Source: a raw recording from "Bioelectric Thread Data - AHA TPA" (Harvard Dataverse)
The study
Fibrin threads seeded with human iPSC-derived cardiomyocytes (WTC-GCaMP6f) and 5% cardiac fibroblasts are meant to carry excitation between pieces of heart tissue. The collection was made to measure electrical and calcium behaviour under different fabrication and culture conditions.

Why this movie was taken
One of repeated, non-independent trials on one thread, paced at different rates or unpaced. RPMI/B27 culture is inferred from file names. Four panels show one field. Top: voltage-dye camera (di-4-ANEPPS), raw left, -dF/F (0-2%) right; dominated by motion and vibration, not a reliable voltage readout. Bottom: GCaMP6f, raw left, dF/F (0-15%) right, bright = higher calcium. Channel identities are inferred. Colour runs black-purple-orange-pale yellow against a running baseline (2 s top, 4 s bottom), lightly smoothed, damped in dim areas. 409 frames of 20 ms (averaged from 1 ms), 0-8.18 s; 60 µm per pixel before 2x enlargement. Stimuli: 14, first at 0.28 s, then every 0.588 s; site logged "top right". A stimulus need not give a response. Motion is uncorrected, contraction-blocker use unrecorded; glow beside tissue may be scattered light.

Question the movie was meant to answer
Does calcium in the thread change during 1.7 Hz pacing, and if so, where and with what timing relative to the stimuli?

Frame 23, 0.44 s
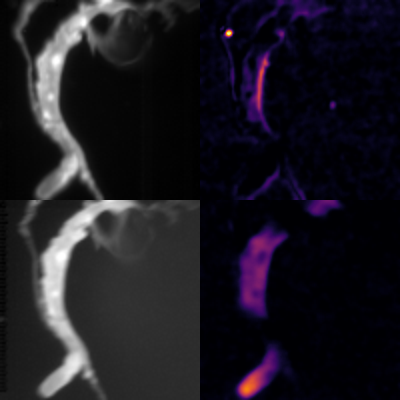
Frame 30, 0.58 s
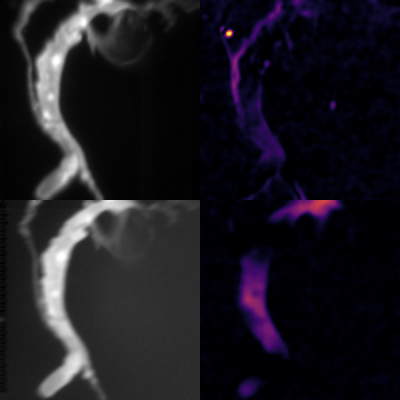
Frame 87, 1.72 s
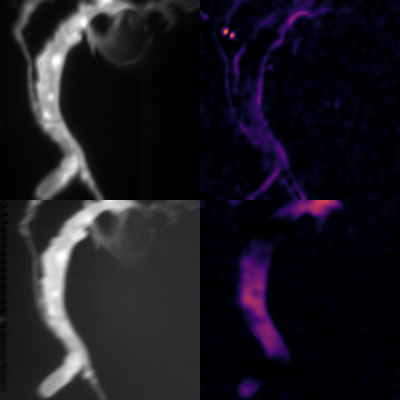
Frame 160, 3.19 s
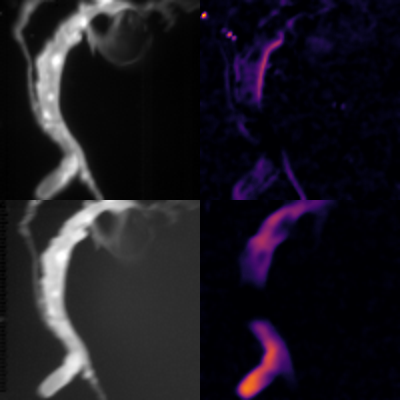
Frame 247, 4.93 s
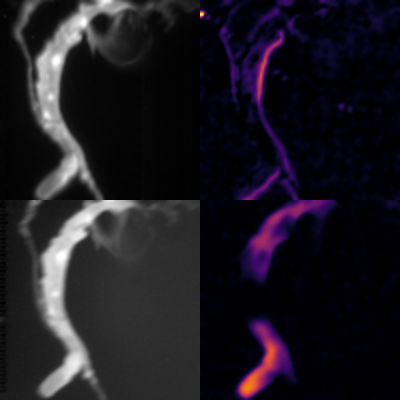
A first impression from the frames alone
The early speeding-up of conduction appears to happen mostly at the weak zone, not along the whole thread. The notes treat the earlier arrival of beats at the junction and the hesitation zone as separate findings; comparing fronts at matched pacing phase suggests they are linked. About 0.75 s after the launching pulse, the front at 0.44 s has only a short inner point below mid-thread. At 1.62 s and 3.97 s, at nearly the same phase, a clear tongue reaches further down, by roughly 0.4-0.5 mm as read by eye on the 60 µm scale. Upstream, fronts at matched phase nearly coincide: in the bend at 0.68 and 3.03 s, and in upper mid-thread at 0.22 and 2.57 s. At the zone itself the front looks flat and nearly stationary (0.92, 2.09, 3.27 s). The upper-mass delay also stays near 0.12 s. This fits a narrow, low-safety-factor segment whose crossing time shortens over the first beats, for example as refractoriness shortens after a rate change, rather than a general rise in conduction velocity. It would make this short segment the likely limit on following rate, perhaps including the every-second-beat response at 2 Hz. The first comparison uses a beat launched before the first logged pulse.

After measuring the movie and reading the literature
Early beat delay clears downstream, not one spot
In one recording of a lab-grown heart-cell thread, the first few calcium waves ran late and each later wave caught up, first above a weak spot, then at it, then below it, so the weak spot supplied most of the catch-up in only one of three early beat-to-beat steps and was not where beats were lost at faster pacing.

A thread of human heart cells carries slow calcium waves from top to bottom. The first reader proposed that early waves became faster mainly at one weak spot above the side stub. The weak spot and the early shift are both real, but they coincide in only one of three early beat-to-beat steps. What caused the shift cannot be tested here: pacing history, voltage and 1 ms data are missing.

The weak spot is a fixed step in arrival time, about 0.3-0.5 mm long, in all four paced movies of this one thread. It is not simply fatigue: in one unpaced event, after more than six quiet seconds, crossing it took about 0.36 s. Poor coupling or a gap is an inference.

The shift is in the raw fluorescence, in both halves of the thread, without measurable image motion, and survives changed smoothing and line width. Compared with late waves, the wave launched before the first logged pulse was already 53 ms late at the spot and 82 ms late at the end. The next was 16 ms late above the spot, lost 32 ms inside it and 15 ms below. The wave after that crossed the spot normally and lost about 14 ms below. The next was nearly normal. The catch-up moved downstream, wave by wave. Synthetic traces show that blur and averaging do not turn an evenly spread lag into such a jump.

Input at the top was regular, so the change arose inside the thread. One reading is that when one part speeds up, the next receives its wave after a shorter interval and conducts it slowly. A local interval of 551 ms preceded the slow crossing and 589 ms the normal one; below the spot, two of two short-interval waves were 7-10% slow. Against this, the same wave slowed only 1-2% just above the spot despite a shortened interval, and the earliest wave's interval is unknown. Gradual adaptation of the cells remains a serious rival.

Two further suggestions fail. From 1 to 1.7 Hz all parts slow by a similar 1.4-1.5 fold, so the spot is not especially rate-sensitive in steady state. Nor does it cause the every-second response at 2 Hz: where the thread enters view, 8 of 16 pulses, strictly alternate ones, already gave no upstroke.

The shift is absent in 3 of 3 other paced trials, suggesting a leftover from an undocumented change before this recording. Interval-dependent conduction and sensitivity at discontinuities are known from models, and rate-dependent slowing from human iPSC tissue. What remains new is one example of the delay clearing region by region. No paper for this dataset was found.

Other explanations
1. Cell-by-cell adaptation after a rate change (recovery or shorter action potentials over beats), reaching downstream cells later because they have had fewer beats at the new rate. FOR: slow residual drift of about 18 ms over waves 2-8; falling diastolic calcium ratio in the first beats; little interval effect just above the zone. AGAINST: abrupt one-wave change at the zone; diastolic fall may be bleaching or baseline drift. About 30%, and it may coexist.

2. The reader's version: shift confined to the zone. FOR: true of wave 0 to 1 (about 31 of 32 ms). AGAINST: waves -1 to 0 and 1 to 2 change elsewhere. About 5% as the whole account; that the zone is one important site is supported.

3. The zone causes the every-second response at 2 Hz. AGAINST: at the first visible pixels of 025, 8 of 16 pulses, strictly every second one, are followed by an upstroke, and the other 8 by none; regions downstream, above and below the zone, show the same 1.0 s rhythm. The loss is at or before field entry. Refuted within the visible path; a zone limit at rates higher than those reaching it is untested.

4. Refractoriness alone makes the zone slow. AGAINST: in unpaced 000, after more than 6 s of quiet, the step was about 0.36 s (half-rise 6.60 to 6.96 s), longer than under pacing. This favours poor coupling or a cell gap. n = 1 event, at another time and with a nearby origin; in 003 the beat began at or beside the step, so no comparable crossing.

5. Artefact of motion, blur, averaging or smoothing. Synthetic traces with 20 ms averaging, noise and spatial blur of 1, 3 or 5 px: an evenly spread 60 ms lag stayed gradual (12, 20, 24, 30, 34, 44 ms; no jump) and a true step stayed a step, apart from a constant offset of about -10 ms. Motion small. Wave -1 nearest the file start is the least secure. About 5%. Remaining 5%: unlisted.

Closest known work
NEAREST OPENED: PMC4267181 (opened, passages), a computer model of infarcted canine tissue: prematurity and conduction velocity of an early impulse change as it travels, and structural discontinuities are where closely spaced impulses fail. Same: local interval sets local speed, with heterogeneities most sensitive. Differs: model and imposed early beats, not a regularly paced train in a very slow human thread. Left as new: seeing the excess delay clear region by region over successive beats in a human thread with a fixed weak spot.

PMC13710728 (opened, passages): human iPSC engineered tissues, voltage/calcium mapping; conduction slows from 1 to 3 Hz, and activation delay grows before block under drug. Same: rate-dependent slowing. Differs: homogeneous at baseline; no fixed step or downstream relaxation in the passages read.

PMC7031392 (opened, passages): iPSC tissue rings, GCaMP waves explained by velocity restitution. Differs: circulating waves, no weak segment in the passages read.

Not opened: PMC4585316 (abstract), slow conduction in mixed cultured strands; PMC6004416 (abstract), fibrin microthread with human stem-cell cardiomyocytes, contraction analysis.

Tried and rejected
Half-rise times alone kept only as a second method, since troughs near the file start could bias wave -1. Downstroke timing, tried to reach wave -2, gave lags at s90-110 of about 83-102 ms, noisy and mixed with decay changes; only a hint. Phase wrapping split waves in the first lag table; unwrapped in a check. Voltage panel gave no usable timing signal. 2 Hz spectral map showed no region following every pulse, later confirmed pulse by pulse. Lateral test failed once on a missing import, rerun in a check. The zone's own lag in control 007 is noisier (62-82 segments up to 4.8 ms), still far below 32 ms. Not possible: 1 ms data, voltage, pacing history, imposed early beats.

